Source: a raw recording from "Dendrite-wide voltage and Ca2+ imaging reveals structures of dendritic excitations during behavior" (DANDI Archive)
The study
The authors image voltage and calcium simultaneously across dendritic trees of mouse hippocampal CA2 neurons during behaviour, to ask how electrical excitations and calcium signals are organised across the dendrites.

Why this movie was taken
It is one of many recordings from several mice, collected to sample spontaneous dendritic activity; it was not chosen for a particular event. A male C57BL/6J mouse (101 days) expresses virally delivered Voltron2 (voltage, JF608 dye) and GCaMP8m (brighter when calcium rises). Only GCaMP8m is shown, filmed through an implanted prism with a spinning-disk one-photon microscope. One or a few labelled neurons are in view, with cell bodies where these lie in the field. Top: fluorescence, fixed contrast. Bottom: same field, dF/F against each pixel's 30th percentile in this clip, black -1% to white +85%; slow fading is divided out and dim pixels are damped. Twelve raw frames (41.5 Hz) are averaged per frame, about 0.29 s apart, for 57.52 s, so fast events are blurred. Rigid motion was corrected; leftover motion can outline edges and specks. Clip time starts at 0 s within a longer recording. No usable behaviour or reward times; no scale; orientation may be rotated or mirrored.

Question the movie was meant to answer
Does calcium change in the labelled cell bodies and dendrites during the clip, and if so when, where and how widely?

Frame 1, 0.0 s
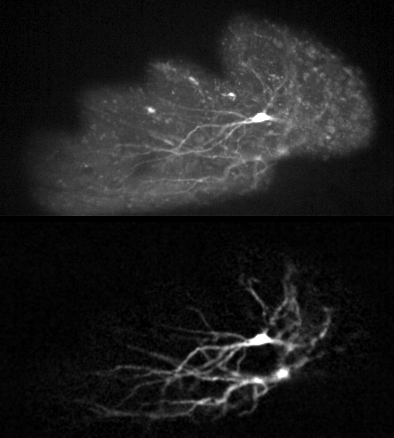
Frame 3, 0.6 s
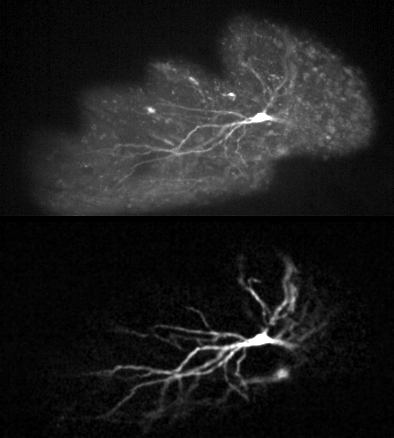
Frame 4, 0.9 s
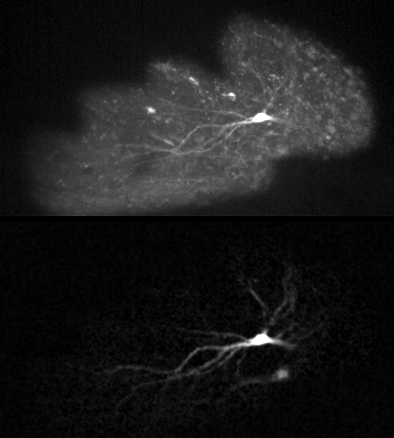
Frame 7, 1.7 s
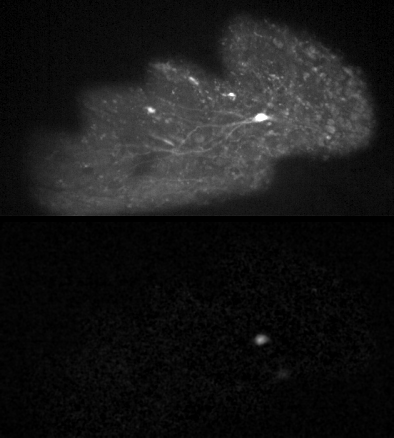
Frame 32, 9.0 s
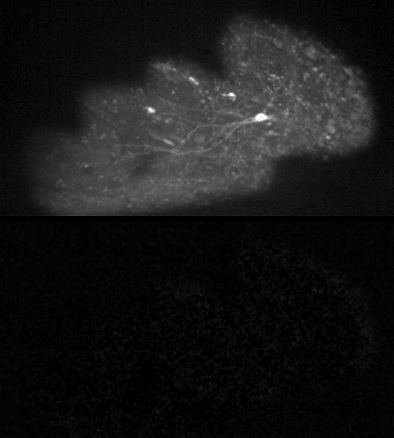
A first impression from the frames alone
All three strong episodes end alike: the edge neuron peaks, then the main neuron fires or continues alone. At 0.0 s both trees are filled, and by 0.6 s the main tree is bright while the edge cell keeps only its soma and a short proximal process. At 45.1 s both trees are filled again, and at 46.0 s the main tree refills with the edge cell reduced to the same soma and process; these two pairs of frames look very alike. The second episode follows the same order, with the edge peak at 20.2 s and a main-only burst at 20.8 s. The summary called the opening an exception because the edge cell faded first there. It fits the others if the clip begins near the end of an episode. A fixed order of bursts would suggest structured timing, such as offset firing fields or inhibition of the edge cell, more than independent bursting under a shared drive. The mechanism is a guess.

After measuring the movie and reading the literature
Two neighbouring neurons repeat one firing order
In all three strong bouts of activity seen in one pair of mouse brain cells, one cell peaked and faded while its neighbour brightened once more, but three bouts, one of them cut off, are too few to tell a true fixed order from one cell simply firing for longer.

What cannot be tested comes first: with no position, running or voltage, and three episodes of one pair, the cause of the order stays open.

Calcium in two neighbouring hippocampal CA2 neurons rises together in three strong episodes. In 3 of 3 the edge cell peaks and fades while the main cell brightens again or is still brightening. In dendritic pixels belonging to one cell only, main rises 20, 26, 33% in the opening while edge falls 34, 25, 10%. At 20.8 s main goes from 12 to 19% while edge falls from 9 to 6%. At 46.0-46.3 s main goes from 6 to 15% while edge falls from 16 to 5%. Pixels chosen in one episode and read in the others give the same order, with main's last clear activity 1, 2 and 3 frames later, and assumed bleed of up to 16% does not alter it.

The reader was right about the opening. At the first frame both somata are about 1.5-2 times brighter than if activity had just begun (33 v 17% and 101 v 68%), so the clip opens inside an episode. 

The rule is weaker than its title. Main fills about 60% of active bins, so ending last twice has a chance of about 0.38 under random mixing, roughly 0.23 for three. Main's last burst in episode 3 is small and fails a strict threshold in two of three masks. Cumulative activity in episode 2 ends later in edge, and a faint edge residue accompanies main's last burst there. The more solid feature is that edge lags main by 0.6-0.9 s in 2 of 2 complete episodes, and main starts first in both.

The ending repeats in 0 of 5 other mice. In C017 one cell led in 3 of 3 joint events, but the follower finished last in the 2 seen to the end. In C009 the order varied. The finding belongs to this pair.

The plainest reading is offset, unequal activity windows under a shared drive. Neighbouring place or time fields met again about 25 s later would do this; the label VR2 makes it plausible, and nothing here tests it. CA2 place cells that keep their position across laps are already reported, as are ordered track sequences. Inhibition of edge has no specific support, as edge often rises while main is strong. The preprint could not be read. The decisive test is the whole recording with 1 kHz voltage and position: many episodes, spike-timed last bursts and shuffled order.

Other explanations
1) Main is merely the more active cell and bursts mix at random under one shared drive: about 33%. It fills 10 of 16 and 9 of 15 active bins, so ending last has chance about 0.6 per episode, 0.38 for two and about 0.23 for three (inference). The ending alone cannot reject this; the repeated lag argues against complete mixing, with n=2.
2) Inhibition or mutual suppression: about 5%. Edge often rises while main is strong (f153-156), against simple suppression of edge by main. Main's dips at f72 and f159, just after edge maxima, would fit suppression of main equally well. Untested.
3) Artefact: about 2% for the order. Bleed, saturation (main soma saturated) and pixel selection were tested with exclusive, cross-validated masks. The persisting edge soma and short process are slow calcium decay (fitted soma tau about 0.6 s), not a distinct state. Averaging 12 raw frames blurs single spikes and cannot swap events 0.6-0.9 s apart, though the 1-frame difference in episode 1 is at its limit. One-photon projection mixes overlapping trees, but not exclusive branches. Excerpting does matter: it cut episode 1 and is why the first reader thought it an exception.
4) 0.0 s is an onset: contradicted by soma calcium.

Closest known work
Nearest: PMC9393711 (opened, passages): rat CA1 and CA2 place cells keep the same firing position across blocks of laps, and overlapping pairs were cross-correlated. Same: overlapping, repeatable activity with pair lags. Differs: tetrodes, rats, position known, CA2-CA2 pairs too few to analyse. Left as new here: only one CA2 pair seen side by side with whole trees, in three episodes.
PMC6408330 (opened, passages): ordered place-cell firing on tracks and theta sequences; differs: populations, rats, position known.
PMC10550285 (opened, passages): models pair lags of overlapping place fields from behaviour or intrinsic wiring; differs: theory, theta timescale.
PMC13475495 (opened, passages): in vivo dendritic calcium of CA3 pyramidal cells in virtual reality; differs: CA3, dendrite v soma.
PMC12411278 (not opened, abstract seen): refers to pyramidal sequences in CA1.

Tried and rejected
Saturated soma traces for order (replaced by exclusive dendritic pixels). Unmixing with an edge map that contained part of the main soma (repeated with somata excluded). NMF mixed soma and dendrite kinetics. The 1% bleed estimate of a check was circular; re-measured in lone main events it is -8 to +20%, near zero in most, and up to 16% did not change the order. Cumulative end times gave the opposite order in episode 2 and mixed or tied order in episode 3. An onset at 0.0 s was tested and rejected. A general rule that the leader ends last fails in C017 and C009.

